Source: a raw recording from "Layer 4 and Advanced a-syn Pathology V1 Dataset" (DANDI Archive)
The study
Alpha-synuclein preformed fibrils, which seed Lewy-like aggregates, were injected into mouse primary visual cortex (V1). Neuronal calcium was then imaged in vivo, in layer 4 at 3-6 months after injection and in a second mouse line at a later stage of pathology.

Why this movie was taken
It is one of many runs collected to follow V1 activity after injection; nobody chose it for what it shows. It is a spontaneous activity run (no stimulus is listed) in a live Scnn1a-Cre:GCaMP8s mouse, 4 months after injection. The file does not say whether this mouse got fibrils or was a control. GCaMP8s, mainly in layer 4 excitatory neurons, brightens when they fire; it does not label aggregates. Left: two-photon fluorescence, fixed contrast. Right: same field, dF/F above each pixel's 30th percentile in this clip, black 0% to white +132%; fine speckle is noise and embossed edges are tissue motion. Imaged at 10 Hz; four raw frames are averaged per movie frame (0.4 s), so faster events are blurred. The clip has 150 frames, 0 to 59.6 s, from raw frames 20-619 of 3000. Frames were rigidly aligned and smoothed. No spatial scale is recorded; orientation may be rotated or mirrored.

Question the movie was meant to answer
Which cells, if any, change in brightness during the run, when, where, and how are any changes related between cells?

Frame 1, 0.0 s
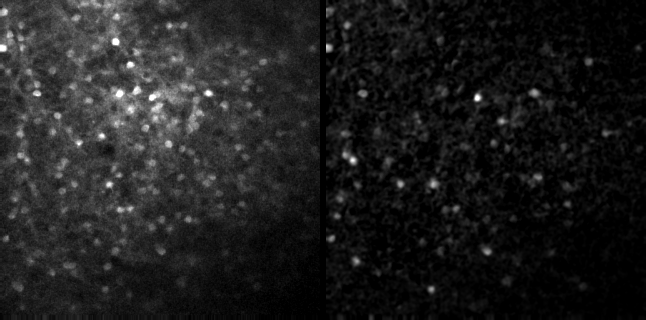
These are layer 4 excitatory neurons of mouse visual cortex, the main cortical target of visual input relayed by the thalamus. They also excite one another, are held in check by local interneurons, and send activity on to the upper layers. With no stimulus listed, their firing should reflect ongoing thalamic drive, recurrent input and the animal's arousal. Each spike opens voltage-gated calcium channels, and GCaMP8s brightens as it binds the incoming calcium, then dims over some hundreds of milliseconds as the cell clears it. Interneurons and thalamic axons are mostly unlabelled, so their influence has to be inferred. Alpha-synuclein aggregates could disturb this balance through synapse loss or altered excitability, but this animal's treatment is unknown and aggregates are not visible.

The network is sparsely active now. Of well over a hundred labelled somata, only a couple of dozen stand clearly above their own baseline, a few strongly. They are scattered among quiet neighbours, which argues against a population-wide burst at this moment. Several of the brightest somata in the raw image show little dF/F, so their brightness probably reflects indicator level or steady resting calcium. The active cells' calcium rises began before or within this first frame, so their onset order cannot be known. The small dark gap among the cells is probably a blood vessel.

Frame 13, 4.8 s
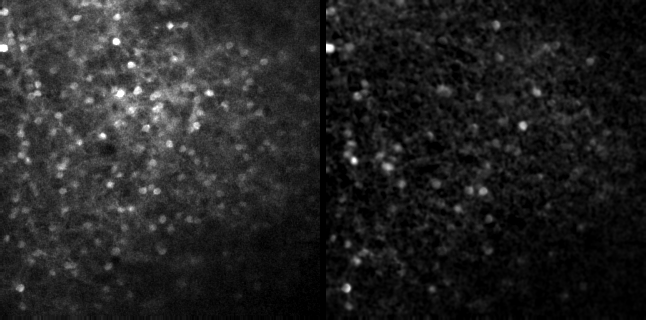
Activity passes from one small set of layer 4 neurons to another while the total stays sparse. Several neurons active at the start fade within 1-2 s, as expected when firing slows and calcium is cleared. One soma in a tight cluster near the lateral edge of the field stays bright throughout, far longer than one GCaMP8s transient, so it is probably firing repeatedly. Its neighbour switches on sharply by 1.6 s, and a third cell touching it peaks near 3.2 s; both then decline. These staggered rises suggest overlapping input or local excitation, though chance remains possible.

The strongest new burst is in a lower lateral neuron, which goes from about 25% to over 160% above baseline between 1.2 and 2.0 s and has lost more than half of that by 3.2 s. By 2.4 s several scattered neurons have risen with or just after it, among them one that flares, dims and rises again at 4.8 s, consistent with two bouts of firing. From 4.0 to 4.8 s a second set of distant cells, including an adjacent pair, brightens together. Shared thalamic or arousal-related drive could link the members of each set, but most neurons remain quiet, so these are partial co-activations at most.

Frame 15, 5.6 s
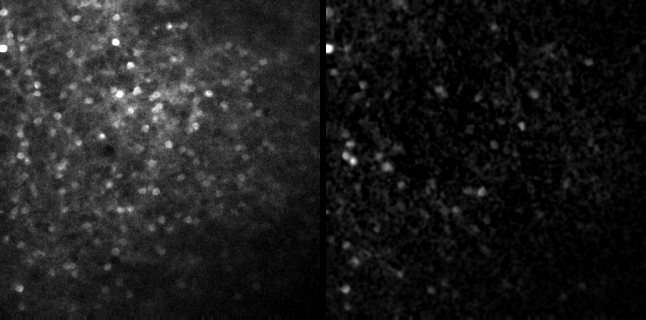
The partial co-activation is ending: most of the layer 4 neurons that brightened together by 4.8 s are now clearing calcium, with little sign that they recruited their neighbours. The strongest central neuron loses much of its signal over 0.8 s. In the adjacent pair, one soma nearly fades while its partner stays clearly active, so touching cells do not simply mirror each other; they probably fired different numbers of spikes. The diffuse signal between somata also falls, which could mean less activity in surrounding dendrites and axons, although a slight tissue shift may contribute.

The cluster near the lateral edge goes the other way. Its persistent soma remains bright while an adjacent neuron strengthens from 4.8 to 5.6 s, and a third cell beside them brightens weakly. Renewed firing here as distant cells quiet favours local excitation or input specific to this group over one field-wide drive, but does not separate the two.

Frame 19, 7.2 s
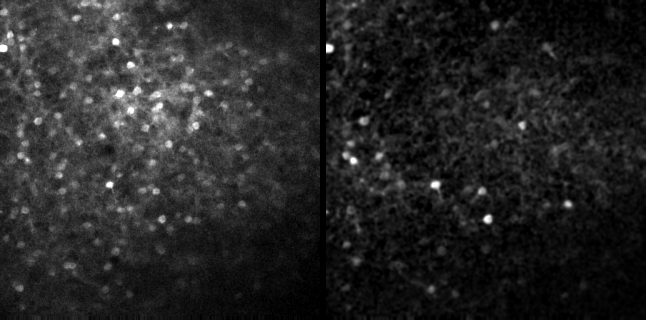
A new, sparse set of layer 4 neurons starts firing as the last co-activation finishes fading. One soma begins to brighten by 6.4 s and is strong by 6.8 s, while a neighbour and a more distant cell jump from near baseline between 6.8 and 7.2 s. Their abrupt rises suggest brief spike bursts. Several weaker, scattered cells step up in the same 0.4 s, so some common input at that moment is plausible. The neighbour's proximal process, probably a dendrite, lights up with its soma, as expected if spikes spread back into it and open calcium channels there.

Diffuse signal between somata also grows from 6.4 to 7.2 s. Shared drive to dendrites and axons could be returning, but otherwise silent somata brighten by about 6% too, so part of the rise is a field-wide change in brightness, not local neurite activity. Individual cells still diverge: a soma that peaks at 6.8 s is already dimming at 7.2 s, and in the lateral cluster the persistent soma strengthens and a neighbour rises with it while the cell touching it merely holds.

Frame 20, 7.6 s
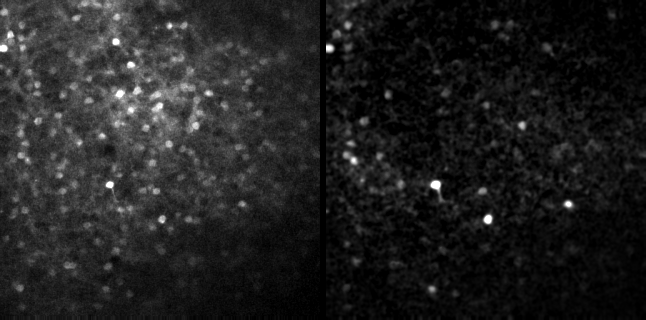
The three strongest newly active layer 4 neurons are all still gaining calcium, while several of their neighbours already clear it. The neuron with the lit process brightens further between 7.2 and 7.6 s, and the two other strong cells gain even more clearly, from about 110-125% to 165% above baseline. GCaMP8s rises quickly, so all three probably kept firing, although a burst starting late in the previous 0.4 s average would look similar. The process also brightens and can be followed farther from the soma, while fine processes elsewhere fade, which supports real calcium entry into a probable dendrite rather than a focus effect.

A soma lying between one of the strong cells and the process-bearing neuron dims. A few neurons near one corner of the field brighten modestly together, while the lateral cluster weakens.

Diffuse signal between somata falls back within 0.4 s, so the earlier suggestion of returning shared drive now looks weaker; a brief input or a passing field-wide brightness change fits better. Activity remains confined to scattered cells, with no sign of spread to most neighbours.

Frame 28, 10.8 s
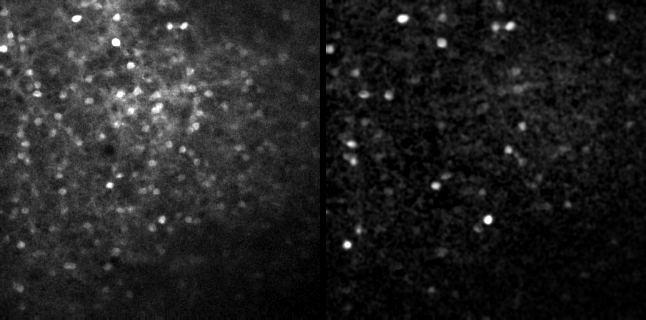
Layer 4 goes through another partial co-activation as some of the earlier set clear calcium. Between 8.4 and 9.2 s a central soma, one near the lower lateral margin, one of a close upper-margin pair and a cell near an upper corner all rise steeply; the central one jumps from about 40% to 157% above baseline in a single 0.4 s step. The lateral-cluster soma and a strong early cell strengthen again at the same time, probably firing anew. Another distant neuron follows by 9.6 s, and more cells strengthen at 10.4 and 10.8 s. So many separated cells rising within a second favours shared thalamic or arousal-related input, slightly more than chance alone, but most cells stay quiet and no travelling wave appears.

In the close upper-margin pair, one soma is strong by 9.2-9.6 s and its partner only by 10.4 s, so they probably spiked separately.

The neuron with the lit process loses its process signal by 8.8 s, while its soma stays bright through 9.6 s and then dims. A thin dendrite, with more membrane per volume, should clear calcium faster, though focus could contribute. Another early cell remains bright throughout, probably through repeated firing.

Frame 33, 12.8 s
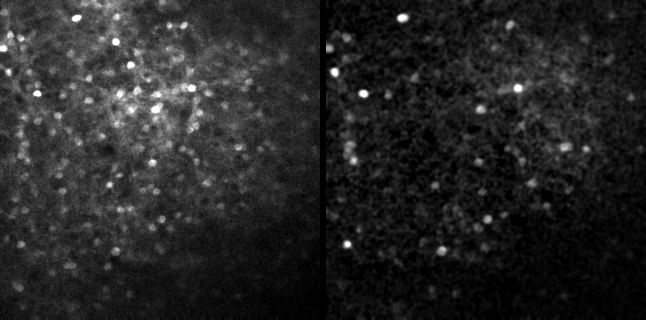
Several layer 4 neurons begin firing almost together and then hold their calcium high, while much of the previous set shuts down. A central soma and a soma toward the lateral edge both leave baseline within the 10.8 s frame and are strong by 11.2 s; a cell at the field margin joins them by 11.2 s, going from about 37% to 130% above baseline in one step, and a soma near the central one rises with them. All four remain active at 12.8 s with almost no decline. GCaMP8s would dim appreciably over that time after one brief burst, so they probably kept spiking. Their matched onset across the field suggests common input, though a few cells among so many quiet ones could still coincide by chance.

Other neurons build slowly: two toward the opposite side and one lower cell strengthen over 1-2 s, as if accumulating calcium from repeated spikes. A faint band beside the central soma persists and may include another cell's neurites as well as its own.

The close pair dims unequally, again indicating separate firing.

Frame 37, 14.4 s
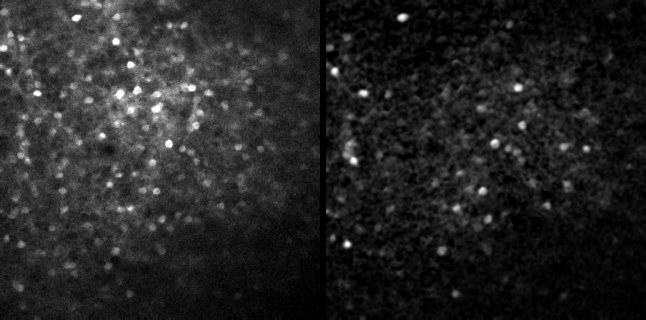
A few layer 4 neurons in the centre of the field now take over as the earlier sustained firing winds down. Three separate somata brighten from 14.0 to 14.4 s: one goes from faint to among the brightest there, and two lower cells strengthen alongside it. Their matched timing could reflect shared input, but the cells between them stay quiet and three could coincide by chance. The strongest cell's nearest neighbour peaked earlier, near 13.6 s, and was already dimming. That order would allow local excitation, but one event cannot establish a connection. Another soma rises from 12.8 to 13.6 s and then holds, probably through continued spiking.

Of the cells that started together near 11 s, the central soma stays bright until 14.0 s and then dims, while its nearby partner fades over the whole interval. If common input started them, it did not keep them in step. The band beside the central soma largely disappears by 13.6 s while the soma remains bright; another cell's neurites, faster dendritic clearance or a focus shift could each explain this.

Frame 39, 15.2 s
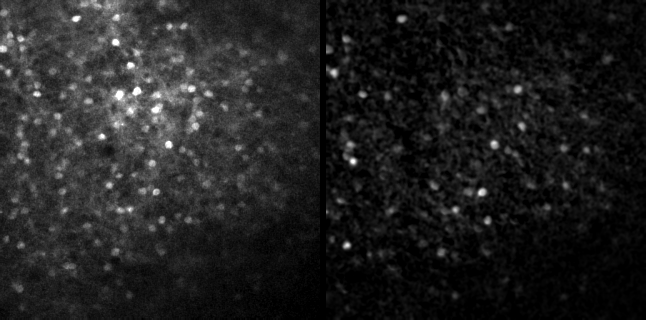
Layer 4 activity is subsiding, with little new recruitment: many neurons that were firing at 14.4 s are now clearing calcium, while a few sustain it. Two strong somata in different parts of the field dim through 15.2 s, and several weaker cells on the far side fade too, consistent with firing that has stopped or slowed.

Against this decline, one lower central soma strengthens by about a third and is among the brightest, and the soma in the lateral cluster largely holds, so both probably keep spiking. Beside that central soma, a fainter neighbour keeps the signal it had at 14.4 s while cells around it fade, which could reflect weak continued firing or light from the bright cell. One upper central neuron also strengthens modestly.

Diffuse signal between somata falls as cells fade, suggesting less activity in surrounding neurites, although tissue motion around 14.8 s makes this and the weakest changes less certain. The uneven decline argues against a uniform, network-wide shutdown.

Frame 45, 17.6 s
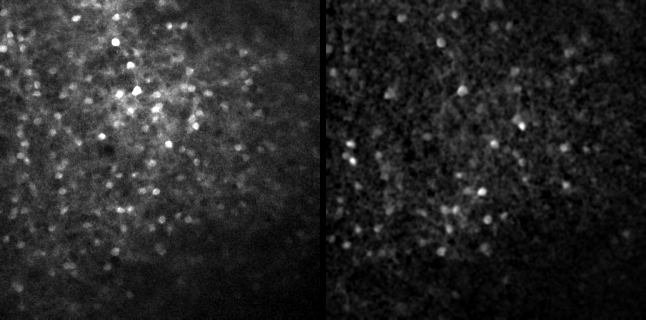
Layer 4 activity recovers from a brief lull, mainly as a local group in the lower central field becomes active again. The brightest soma there peaks at 15.6 s and dims until 16.8 s. It brightens again at 17.2 s, when a small soma above it and a close pair below also rise; these mostly hold at 17.6 s. The rise suggests input reaching this group together, perhaps with recurrent excitation. Diffuse signal rises too, fitting greater neurite activity, but a focus shift could exaggerate the weaker changes.

Other neurons keep their own timing. One on the other side of the centre jumps at 15.6 s and stays strong past 17 s, probably through repeated spikes, while a hazier patch beside it grows late and could be a neighbour or a dendrite. An upper central soma builds from 16.8 to 17.6 s. In the lateral cluster, a second soma strengthens by 16.0 s beside the persistent one, and both remain active, while a lower lateral cell fades.

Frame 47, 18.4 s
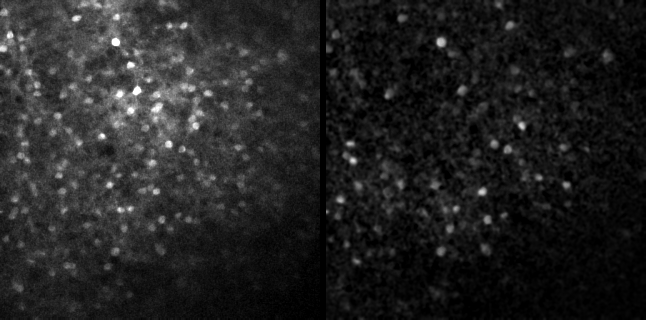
The lower central group's shared activity is ending while a dispersed set of layer 4 neurons starts firing. The brightest lower soma slowly dims, and one member of the close pair weakens by 18.4 s while its partner loses less. Whatever input brought them up together did not hold them at equal firing.

Recruitment is now scattered: a soma near the upper field margin keeps brightening, a new neighbour stands out beside an already active central neuron at 18.4 s, another cell on the far side jumps from near baseline in the same step, and a far lateral cell is already rising at 18.0 s. The central neuron does not brighten as its neighbour rises, so spilled light is unlikely to explain the rise. Loosely shared input could contribute, but most cells stay quiet. The upper central soma that built up until 17.6 s has already lost about a third of its signal, so its firing has probably slowed.

The hazier patch fades faster than the strong soma beside it, which fits a dendrite clearing calcium or a separate neighbour. Diffuse signal also falls, suggesting less neurite activity, although a focus shift could contribute to both.

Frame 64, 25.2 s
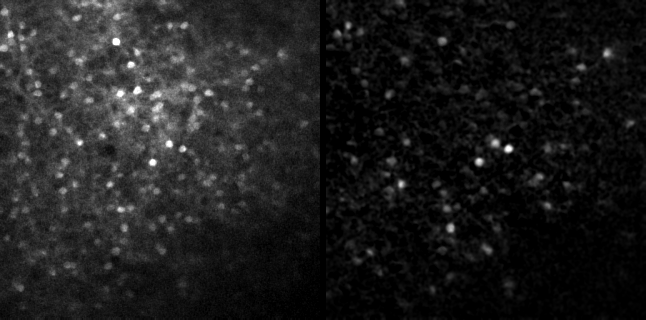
Layer 4 activity concentrates in three neighbouring central neurons, which are recruited one after another. Two are only moderately active until 19.6 s; one climbs steeply to 20.4-20.8 s, its partner strengthens by 21.6 s, and both stay bright through 24.0 s, so they probably keep spiking. A third beside them grows slowly from 20.8 s and then climbs faster after 22.8 s to be among the brightest by 24.0 s. This order would allow local excitation, but delays of a second or more are far longer than a synaptic one, so separate responses to slowly varying shared input are at least as plausible. By 25.2 s the third neuron and one of the pair have eased while the other stays bright.

Lower central neurons brighten together with the diffuse signal at 21.6 s, suggesting brief shared input; two fade by 22.8 s, but others persist. The strong upper central soma dims gradually after 20.8 s. The long-active lateral-cluster soma, which strengthened again around 21 s, falls after 24 s to its lowest level so far at 25.2 s, as if its firing pauses or slows. Tissue motion at 24.0-25.2 s makes weaker changes uncertain.

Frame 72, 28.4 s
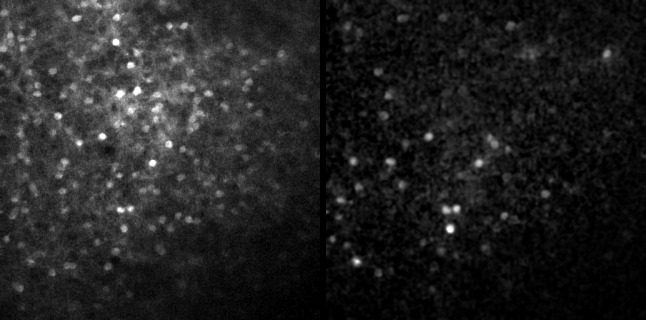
Layer 4 firing shifts from the central trio to a lateral set and a compact lower group. Between 25.2 and 26.0 s the long-active lateral-cluster soma resumes, going from about 45% to over 130% above baseline, and at least five other neurons in the same half of the field rise with it. Diffuse signal falls meanwhile, so field-wide brightening cannot explain them; shared input or recurrent excitation within that region is plausible, and chance less so. The cluster soma then decays slowly after 26.4 s.

In the trio, the brightest soma at 25.2 s loses most of its signal by 27.2 s and a neighbour fades too, as firing slows and calcium is cleared; the third stays active, probably still spiking.

In the lower group, one soma of a touching pair rises with the 26 s set, its partner catches up by 28.0 s, and the soma beside them dims until 26.4 s, then climbs to become the strongest by 28.4 s. The different time courses argue against spilled light. Steps this slow suggest drifting input, perhaps with recurrent excitation, rather than a single synaptic chain. A soma near the vessel rises at 26.8-27.2 s and holds. Diffuse signal grows at 28.0-28.4 s, possibly from neurite activity, although a focus shift could contribute.

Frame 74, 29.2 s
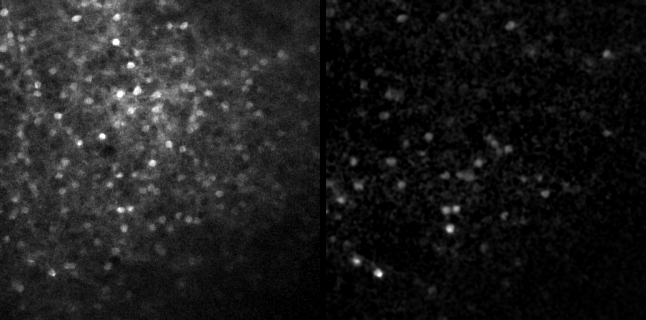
Most of the layer 4 neurons active at 28.4 s are now clearing calcium, while one neuron near a lower corner of the field fires strongly. It is faint at 28.4 s, clearer at 28.8 s and among the brightest by 29.2 s, reaching about 120% above baseline, so it probably fired a burst or accelerating spikes. A nearby soma was already bright and dims slightly as this one rises, which rules out simple light spill. Local excitation or shared input with different timing could link them, but one sequence cannot show a connection.

The lower group loses its drive as a unit: the touching pair and the soma below it each give up about a quarter of their signal within 0.8 s. The soma below remains the strongest only because it started highest. The neuron near the vessel and a bright central soma also fade, and the lateral-cluster soma keeps declining, consistent with slowing firing.

Diffuse signal falls within 0.8 s, so the input suggested at 28.4 s, if real, was brief. A few weak cells and an elongated patch emerge together above the lower pair, but a focus or motion shift could explain both changes.

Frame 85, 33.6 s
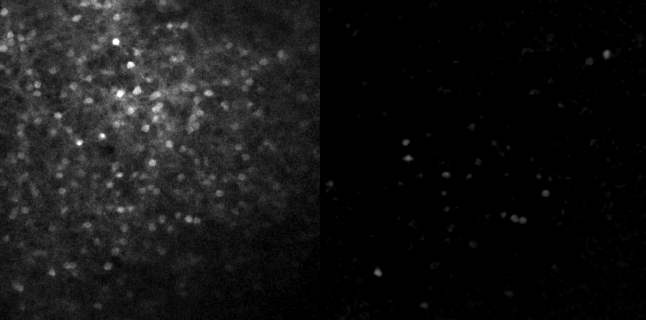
Layer 4 passes through a brief partial co-activation and then quiets broadly. The earlier lower group has largely cleared its calcium by 30.8 s. Between 31.2 and 32.0 s, a soma above it goes from faint to among the brightest, while a neuron near the vessel, a close lower lateral pair and a far-margin cell also strengthen. The corner neuron, which dimmed after 30.0 s, rises again with them, suggesting a second bout of firing. Such separated cells rising together would fit shared thalamic or arousal-related drive, but only a handful take part, so coincidence is not excluded.

By 33.6 s most of these cells are dimming, and the diffuse signal has fallen to its lowest so far. Less neurite activity could contribute, but silent somata fade by about 16% with it in every part of the field. Such a change need not be neural: in mouse V1, blood-flow changes alone alter the brightness even of GFP, which does not sense calcium (PMC12119086), and movement in depth would act similarly. The two near-vessel neurons and a few others still stand out above this fall, through slow clearance or continued spiking.

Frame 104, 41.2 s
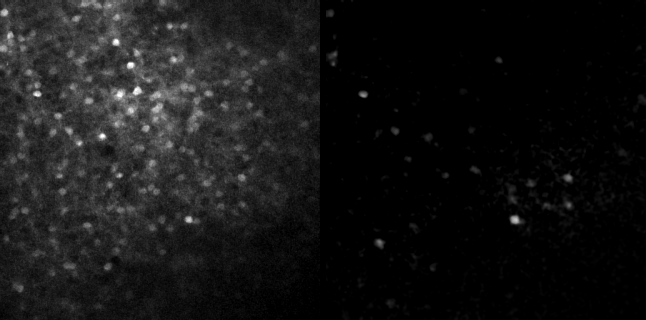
Layer 4 recruits a scattered set of neurons one after another, and then the whole field dims before firing restarts locally. By 36.0 s the soma below the vessel that burst at 32 s is again among the brightest in the field; others toward several margins switch on between 35.6 and 37.6 s. Their spread onsets fit individual timing or slowly varying input better than one shared volley. Diffuse signal grows until about 38 s, then collapses within about a second: by 39.2 s even silent somata have lost about a sixth of their brightness in all parts of the field, the deepest such fall so far. A purely neural withdrawal of drive would not be expected to act so evenly, so blood flow or movement in depth probably contributes.

Cells still differ within it. In the close lower pair, the two somata match at 34.8 s, one pulls ahead by 36.0 s, its partner catches up by 37.6 s, then only the first stays bright and strengthens again by 41.2 s, probably by renewed spiking. The soma below the vessel dims at 37.6 s and partly recovers by 38.4 s, consistent with two bouts.

By 41.2 s a soma near one lateral margin and another in the lower field have also strengthened, with patchy diffuse signal confined near the pair, suggesting more local input or uneven tissue motion.

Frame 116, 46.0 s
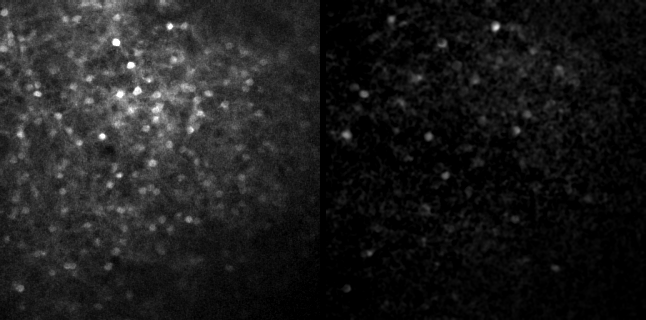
Layer 4 firing moves from the lower pair to a small group around the vessel, whose neurons are recruited over about two seconds. Beside the vessel, one soma jumps between 42.0 and 42.8 s while its neighbour strengthens. By 43.6 s the first is dimming as a soma at the vessel's edge and another below it rise, the latter peaking near 44.4 s. These delays are too long for a single synaptic chain, so drifting local input, perhaps with recurrent excitation, is more plausible. The lateral-margin neuron stays bright through 45.2 s, probably by repeated spiking, while the lower pair gradually clears its calcium.

Diffuse signal flashes up at 42.0 s with little somatic recruitment and is gone by 42.8 s, so a focus shift is as likely as neurite activity. Its return is different: it begins in the upper field at 45.2 s, with a strong soma near the upper margin, then widens by 46.0 s as several separated neurons brighten weakly. Another partial co-activation may be starting, though a focus change could add to it.

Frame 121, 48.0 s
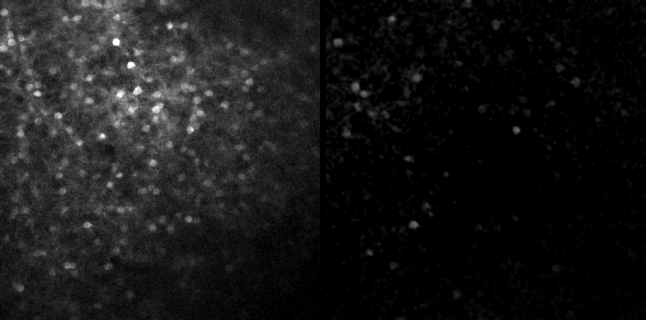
The field-wide brightening that began in the upper field is short-lived. Diffuse signal peaks near 46.4 s and has largely gone from the centre by 48.0 s. Only a few layer 4 somata rise clearly with it, and silent somata fade by about a tenth afterwards, so it gives little evidence of a shared volley of spikes; a depth or blood-flow change fits at least as well, and motion around 47.2 s blurs the course. The upper-margin and central somata dim as they clear calcium.

Single neurons keep their own timing through this decline. Lateral to the vessel, one soma strengthens by 46.4 s, stays strong to 47.2 s and then dims, consistent with several spikes and then fewer. An elongated neighbour peaks at 46.8-47.2 s, and a cell farther out only at 47.6 s. This outward order would allow local spread, but three cells could line up by chance. In the lower field, one soma jumps at 46.8 s and fades, and another jumps at 47.6 s, probably separate brief bursts.

By 48.0 s the remaining activity lies mainly in the upper lateral field, where two somata strengthen amid patchy diffuse signal, suggesting more local input.

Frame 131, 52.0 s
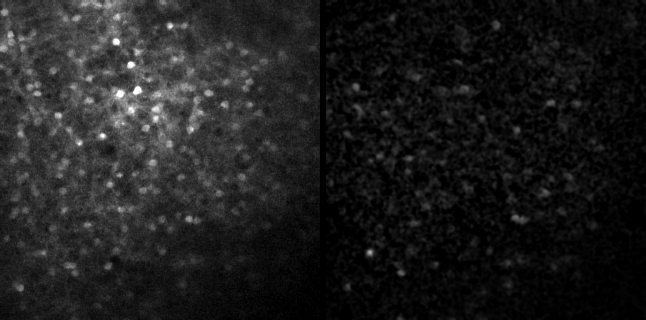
The upper lateral layer 4 group gains firing briefly and then winds down, as activity passes to scattered cells elsewhere. A soma beside the pair already active at 48.0 s jumps to among the group's brightest by 48.8 s; all three then dim gradually, consistent with slowing spikes. Local input or recurrent excitation could have brought it in.

Diffuse signal spreads from the upper field at 48.8 s to much of the centre by 50.0 s, while few new somata become strong. Weak neurite activity is possible, but a focus shift fits equally well. An upper central neuron then brightens strongly by 50.8 s, with two close somata lateral to the vessel and a lower cell. Their similar timing allows shared drive, yet by 52.0 s most have dimmed even though fine diffuse signal persists across the field, so that signal poorly predicts somatic firing here.

A lower lateral neuron, strong from 48.8 s, weakens around 51 s and recovers by 52.0 s, probably through renewed spiking.

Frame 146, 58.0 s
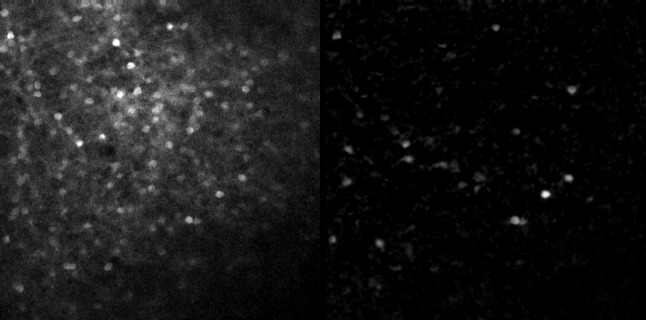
A small lower group of layer 4 neurons holds most of the strong activity, and its members take the lead in turn. A touching pair is weak at 52.0 s, strong by 52.8 s, and climbs again to a second peak near 56.0 s before fading, so at least its brighter member probably keeps spiking. A soma farther out is moderate until about 55 s, then climbs to a peak of about 130% above baseline at 57.2 s and is the field's brightest at 58.0 s although already lower. A third, outermost cell peaks near 55.6 s, before that soma. This order does not fit simple outward spread; slowly varying shared input with recurrent excitation is more plausible.

Elsewhere, an upper-margin neuron rises at 53.6 s, holds to about 55 s and clears slowly. Two somata lateral to the vessel stand out together at 56.8 s and stay visible at lower levels, although the lower was already weakly active.

Diffuse signal returns at 55.2-56.0 s and nearly vanishes by 58.0 s while these somata stay active. Silent somata fade by about a tenth with it, so the change is probably not purely neurite activity, and local firing outlasts it in either case.

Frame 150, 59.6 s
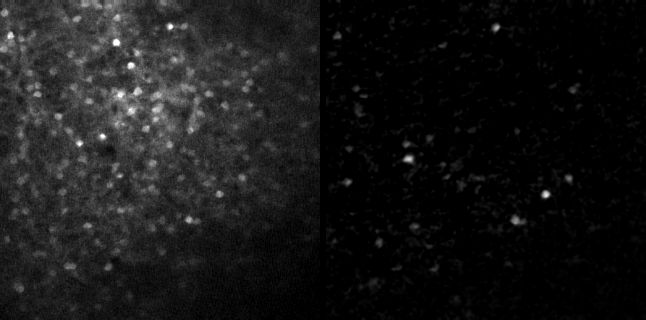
Layer 4 stays mostly quiet as the clip ends, with one sharp new burst beside the vessel. The lower of the two somata lateral to it eases after 58.0 s, stays flat to 59.2 s, then more than doubles in a single 0.4 s step at 59.6 s, to about 110% above baseline, probably a spike burst on top of weaker firing. Its upper neighbour dims after 58.0 s and recovers only about a tenth of baseline during the jump, so the two are not driven equally and spilled light cannot explain the rise. A distant upper-margin neuron also gains slightly at 59.6 s; shared input is possible, but two cells could coincide by chance.

In the lower group, the strongest soma eases by about a fifth after 58.0 s but stays bright, probably still spiking, while the touching pair and the outermost cell dim. Two lower lateral somata clear calcium, one nearly completely by 58.8 s.

Diffuse signal stays low, so the new burst needs no field-wide drive. Over this minute, small, changing sets of neurons fire amid brief partial co-activations, without a population-wide burst; with treatment unknown, this pattern cannot be attributed to alpha-synuclein.

